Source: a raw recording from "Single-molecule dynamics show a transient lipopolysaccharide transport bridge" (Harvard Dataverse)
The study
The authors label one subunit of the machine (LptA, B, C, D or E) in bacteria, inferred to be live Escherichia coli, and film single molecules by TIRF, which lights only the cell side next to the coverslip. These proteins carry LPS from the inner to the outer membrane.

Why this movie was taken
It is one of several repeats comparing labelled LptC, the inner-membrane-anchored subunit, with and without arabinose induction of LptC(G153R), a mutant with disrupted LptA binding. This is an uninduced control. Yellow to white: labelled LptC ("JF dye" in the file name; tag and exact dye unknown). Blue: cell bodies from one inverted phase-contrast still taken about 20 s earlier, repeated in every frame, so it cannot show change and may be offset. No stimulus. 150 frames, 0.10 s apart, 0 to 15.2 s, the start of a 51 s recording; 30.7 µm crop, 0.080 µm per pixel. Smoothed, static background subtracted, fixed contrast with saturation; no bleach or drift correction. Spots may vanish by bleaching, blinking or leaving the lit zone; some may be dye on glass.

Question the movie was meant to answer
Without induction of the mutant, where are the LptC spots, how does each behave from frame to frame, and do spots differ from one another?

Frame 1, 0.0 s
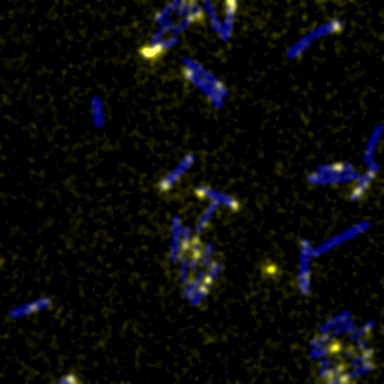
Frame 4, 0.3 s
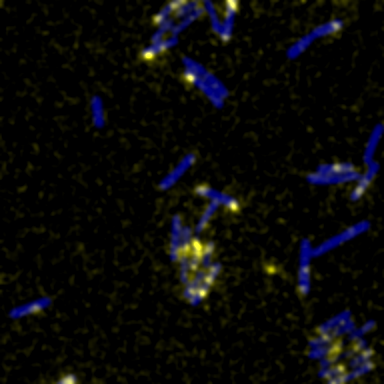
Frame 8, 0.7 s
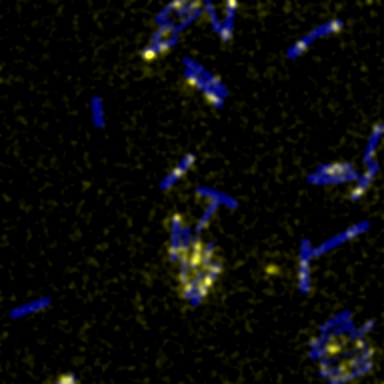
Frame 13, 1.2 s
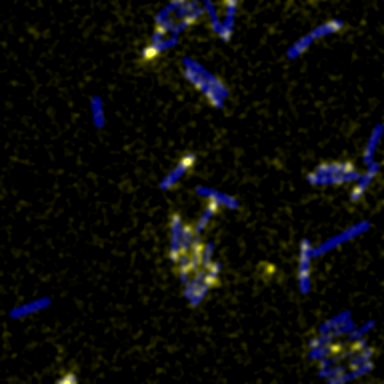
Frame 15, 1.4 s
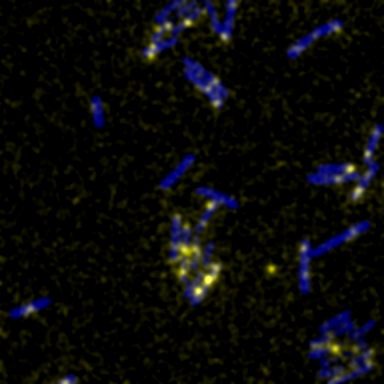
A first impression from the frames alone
One LptC site is held about 10 s, flares several times without moving, goes dark, then is lit again about 3.5 s later. Seen: the spot stays within about 0.25 µm from 0.0 to 9.9 s, flares in place (for example 1.3, 6.5 and 7.1 s), is gone by about 10.4 s, and is bright again within about 0.2 µm from 13.9 s, more loosely by 14.7 s. Established: a single-helix inner-membrane protein should wander this far well within a second. Inference: the flares and relighting suggest a lasting dock, perhaps an LptA-LptD/E site, that holds more than one LptC at times or successive LptC molecules. Blinking of one bridged LptC, overlap with neighbours, or dye stuck under the cell could look the same.

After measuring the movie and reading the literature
Held LptC spot's flares come from beside it
One labelled LptC spot really does stay put for about 10 seconds, but in all 23 of its brightest frames the extra light sits to one side, so the flares look like a second labelled molecule nearby rather than several molecules sharing one dock.

LptC sits in the inner membrane by a single helix and hands LPS to the LptA bridge. A free molecule should wander; one locked in a bridge should stand still. The reader took one spot's flares, and its return after darkness, as a lasting dock used by several LptC. The decisive tests, a second colour on LptD or LptA, fixed cells, dye-only cells and the raw 51 s trace, could not be run.

The stillness is real. The site is lit from 0 to about 10.2 s, and in its calm stretch the centre varies by 0.035-0.050 µm at one nearly steady brightness. An off-cell dye shows no meaningful drift.

The flares do not support a shared dock. Brightness rises to about 1.4-2.2 times calm, but in 23 of 23 flare frames the centre lies to the right of its calm position, by 0.11-0.18 µm in four separate runs. An off-cell dye that brightens about threefold does not shift. Subtracting the steady core leaves an off-centre spot in most flare frames, though frames 49 and 72 are nearly centred. A second emitter beside the core is the best reading. The constant direction and nearly 2 s of lingering argue against random passers-by; a neighbour that is itself held and blinks, or a visitor confined by the cell, fits equally well. Smoothing and saturation merge two such emitters into one spot, which explains the impression of flaring in place.

The end and return are ordinary. The spot dims at frame 100, reappears at 101, and light moves off over 102-104: release, or dye loss with a passer-by. The later light, frames 136-147, is looser, takes 0.17 µm steps and is centred 0.19 µm away. It fails a same-place test at 0.25 µm but passes a looser 0.32 µm one, as do 14.5% of local points.

Other movies narrow the claim. Holds of five seconds or more occur in all six, both arms. Displaced flares reach significance in only 6 of 38 in-cell holds (about 2 by chance) and 0 of 4 off-cell, so the neighbour account is shown for this site only. Held sites relight in 24 of 74 cases against about 11 expected, similarly in both arms, mostly from two movies. Blinking would do this, and it gives no support to LptA-dependent docking.

The source could not be opened. Its title and record make finite LptC holds its subject; PMC11898776, which I opened, cites it for bridge formation. The search found no paper on site reuse, but it is limited. Conclusion: an expected long hold, with probable overlap from a neighbour.

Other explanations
1. Lasting dock holding several or successive LptC at one point, about 8% here. For: as a class, held sites relight above a local null, 14/45 uninduced (null mean 6.5, p 0.002) and 10/29 induced (4.8, p 0.009); 32/38 holds show no significant flare shift. Against: this site's flares are displaced in 23/23 frames and its relight fails the same-place test; blinking would give the class excess; similar rate in both arms.
2. One dye blinking or brightening, about 10% for the flares, 20% for the relight. For: the off-cell dye does this in place. Against: it does not move a centroid.
3. Core is dye stuck under the cell, about 10-15%. For: off-cell emitters sit still for 15 s in 2 other movies. Against: 0-2 off-cell against 10-31 in-cell holds of >=3 s per movie, though cells may trap dye.
4. Processing: drift rejected by the stable off-cell dye. Smoothing (fitted spot sigma 0.24 µm) and saturation do merge near neighbours into one spot, which is why the site looked like one spot flaring in place by eye. The 2D TIRF view cannot separate height, and the 15 s excerpt hides later events.

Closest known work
PMC10842706 (source; could not be opened): by title and record, transient bridges from single-molecule dynamics; long holds expected.
PMC11898776 (nearest paper opened, passages): cites the source for single-molecule detection of Lpt bridge formation in E. coli and argues that outer-membrane docking points are not limiting. Same machine; bulk label, no LptC tracking, no site reuse. What is left as new here: nothing secure; only the class-level relighting lead.
PMC12498426 (opened, search passages only): LptC in vitro; only cites the source.
PMC13742822 (opened, no match): structures; no live dynamics.
PMC7536177 (abstract opening only): seconds-long blinking cycles of other fluorophores, including PA-JF549; same confounder, different dye and system.

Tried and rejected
First hold scans were faulty: NaN centroids from saturated plateaus cut holds short; their counts are discarded in favour of a check. A wrongly placed off-cell reference was corrected in a check. Random in-cell points as relight null (4-6.5%) were too lenient; replaced by local spot positions. 'A passing molecule causes flares at held sites generally' was tested and not supported: 6 of 38. 'Random passer-by' at this site was weakened by the constant direction. Circular-shift tests use few independent flare runs (four here), so p about 0.01 is approximate and uncorrected for 38 sites. Flare heights are limited by clipping.

